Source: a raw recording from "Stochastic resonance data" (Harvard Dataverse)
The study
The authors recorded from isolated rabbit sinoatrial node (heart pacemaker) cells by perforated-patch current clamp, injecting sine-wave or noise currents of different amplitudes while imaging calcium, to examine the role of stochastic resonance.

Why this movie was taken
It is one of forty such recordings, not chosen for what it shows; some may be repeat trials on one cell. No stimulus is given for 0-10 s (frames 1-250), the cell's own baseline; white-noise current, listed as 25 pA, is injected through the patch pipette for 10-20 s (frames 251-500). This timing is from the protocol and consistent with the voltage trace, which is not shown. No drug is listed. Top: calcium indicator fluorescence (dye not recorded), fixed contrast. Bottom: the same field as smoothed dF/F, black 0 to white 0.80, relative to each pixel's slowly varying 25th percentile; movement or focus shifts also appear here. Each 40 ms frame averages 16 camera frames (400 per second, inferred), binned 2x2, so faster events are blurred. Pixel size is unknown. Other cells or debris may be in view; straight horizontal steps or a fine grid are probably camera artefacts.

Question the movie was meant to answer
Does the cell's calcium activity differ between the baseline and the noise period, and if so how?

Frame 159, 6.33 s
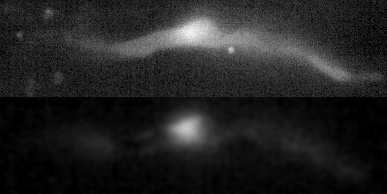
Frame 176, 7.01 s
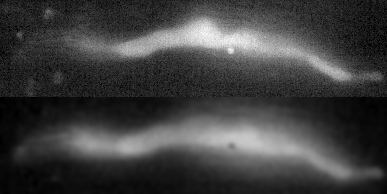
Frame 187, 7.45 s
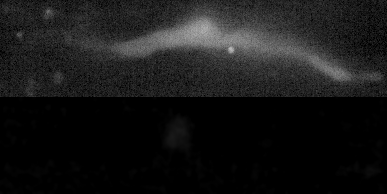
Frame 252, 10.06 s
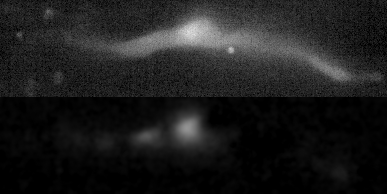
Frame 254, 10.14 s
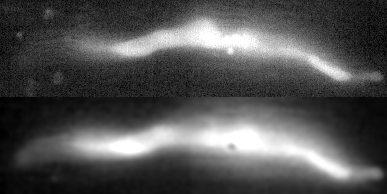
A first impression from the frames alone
Pauses look like missed beats in which the calcium clock keeps cycling. Each pause contains a burst of local release at about the time a beat would be due: 5.77-6.01, 9.42-9.70 and 18.92-19.16 s, the last with a very faint rise along the cell. Calcium then clears, activity returns and a beat follows (the last pause includes a further failed release at 19.28-19.40 s). Inference: stores continue their release-refill cycle while the membrane fails to reach threshold, so pauses are transient uncoupling of the two oscillators rather than a stopped calcium clock. The first failed burst is somewhat early, so exact skipping is not shown. It occurs with and without noise.

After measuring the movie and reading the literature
Long heartbeat pauses contain failed calcium-release attempts
In all three long pauses of this isolated heart pacemaker cell, calcium stores still released calcium in part or all of the cell, but the release died out before a later beat; this looks like the failed beat attempts already described in drug-treated pacemaker cells, and its cause was not tested here.

What is not tested comes first: voltage was not available, so whether the membrane failed to reach threshold is unknown, and a test of whether releases keep the beat's phase came out negative (p 0.21, five pauses in two recordings).

A heart pacemaker cell beats when membrane depolarisation and small calcium releases from its stores help each other. In this cell there are 29 whole-cell transients, median interval 0.64 s, and three long pauses of 1.00, 1.16 and 1.40 s. In 3 of 3, local release begins 0.36-0.40 s after the last peak, as in other cycles, rises to 0.18, 0.31 and 0.32 dF/F against 1.18 for a beat, and collapses before a later beat. The images show bright patches in both arms which clear. That part is seen.

How special it is to pauses is less clear. Only 11 of 28 intervals are long enough for a failed release to be scored. Of these, five exceed every control trace: the three pauses and two intervals of 0.76 and 0.84 s. Smaller bumps do not beat the controls, and my earlier comparison with 20 shorter intervals was biased by their length. Since 20 of 25 ordinary intervals also contain local release, a long interval would be expected to expose some.

One other recording, 597, shows the same in its two longest intervals and not in four other scoreable ones; 616 never pauses, and three movies were not usable.

The idea that the calcium clock keeps cycling through the pause is not established. Burst peaks fall at 0.77, 0.88 and 1.26 of the previous interval. The third pause has several releases, but only the last is clearly shared by separate regions once local background is removed. Bursts are smaller than the usual pre-upstroke signal (0.46), yet 6 of 29 beats started from equally low values, so size alone does not explain failure.

Averaging to 40 ms and out-of-focus light can make releases look more simultaneous than they were; they cannot produce separated travelling patches.

The event is known. In rabbit cells given adenosine it is called a 'failed AP attempt' and read as clock uncoupling (PMC9730041); in guinea-pig cells awakened by cAMP-dependent stimulation, missed ignitions follow failed escalation of local release, with voltage recorded (PMC8063038). The source text read does not describe it in pauses of a firing cell. What remains is an undrugged example in one cell. The deposited voltage traces would decide the mechanism.

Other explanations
1. Ordinary late release made visible by a long interval (about 50%; compatible with failed ignition). For: 20 of 25 other intervals have local release, 17 of 28 intervals are too short to show a failed bump, and a fixed early window does not separate pauses from other cycles. Against: large bursts of 0.30-0.32 that collapse are seen only in pauses 2 and 3.

2. Small membrane events trigger the release (about 25% for pause 3, 10% for pauses 1 and 2). For: at f482, during noise current, separate regions rose together. Against: f473, f477 and f148 are not significant after background subtraction; pause 2 is regional. Voltage untested.

3. A calcium oscillator that keeps its period through the pause (about 10%). Against: p 0.21 and no common same-site interval (medians 0.32, 0.40, 0.18 s).

4. Early release depletes stores and itself prolongs the pause (about 10%). Not separable; next-beat amplitude against preceding interval rho 0.21, p 0.29, or 0.34, p 0.09 without the last beat.

5. Artefact as the cause of the pause bursts (below 3%). The decoded frames are 8-bit, gamma-coded, averaged to 40 ms, binned 2x2 and perhaps filtered in time by the depositors. Averaging can merge separate releases and make them look simultaneous, and out-of-focus light can spread them; it cannot create bright travelling patches with dark cell between them. The bursts are in the raw panel, not only in dF/F. The two-dimensional view cannot show depth. Small bumps (0.06 and below) could be noise or stray light. The excerpt has only 20 s.

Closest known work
Nearest: PMC9730041 (opened at passages): single rabbit sinoatrial cells with adenosine. Local release that fails to grow gives a 'missed attempt' or 'failed AP attempt' (Figure 7D), described as clock uncoupling. Same species, signal and reading. Left as new: at most that it is seen in an undrugged (none listed) firing cell, in 3 of 3 pauses.

PMC8063038 (opened at passages): guinea-pig dormant cells under cAMP-dependent stimulation, with voltage. Two missed ignitions, 'would-be firing', preceded by failed escalation of the release ensemble (Figure 4C). Same event with voltage; differs in species and in cells being awakened.

PMC3695077 (opened at passages): rabbit cells; average local release period predicts cycle length, and release is interrupted by store depletion after each beat. No failed release found in the passages read.

PMC13174630 (source, opened): subthreshold coupled fluctuations in dormant cells.

PMC4337365 (opened at passages): review of dysrhythmic firing; no such recording found.

PMC5612473 (abstract only): guinea-pig local releases coupled to cycle length.

Kim 2018 (Cell Calcium, cited) is probably close but was not found in the open search.

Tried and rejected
Phase with the preceding rhythm: p 0.21 in five pauses. Bumps enriched in long intervals: the count was biased by interval length; withdrawn after a length-matched check and a control-trace check. Repeating cell-wide rises at 0.16 s in pause 3: two of the three tested rises are not significant after local background subtraction. Block-shuffle synchrony within each pause (ratio 2.9-4.6, p below 0.001): real but inflated by optical blur, and it says nothing about phase. Larger beat after a longer interval: not significant. Site-by-site period: none common. Effect of noise current: two pauses lie in baseline (the second ends just after noise onset) and one in noise; too few. Movies 612, 592 and 577: unusable. A check failed on a syntax error. Not possible here: voltage, store content, more pauses.

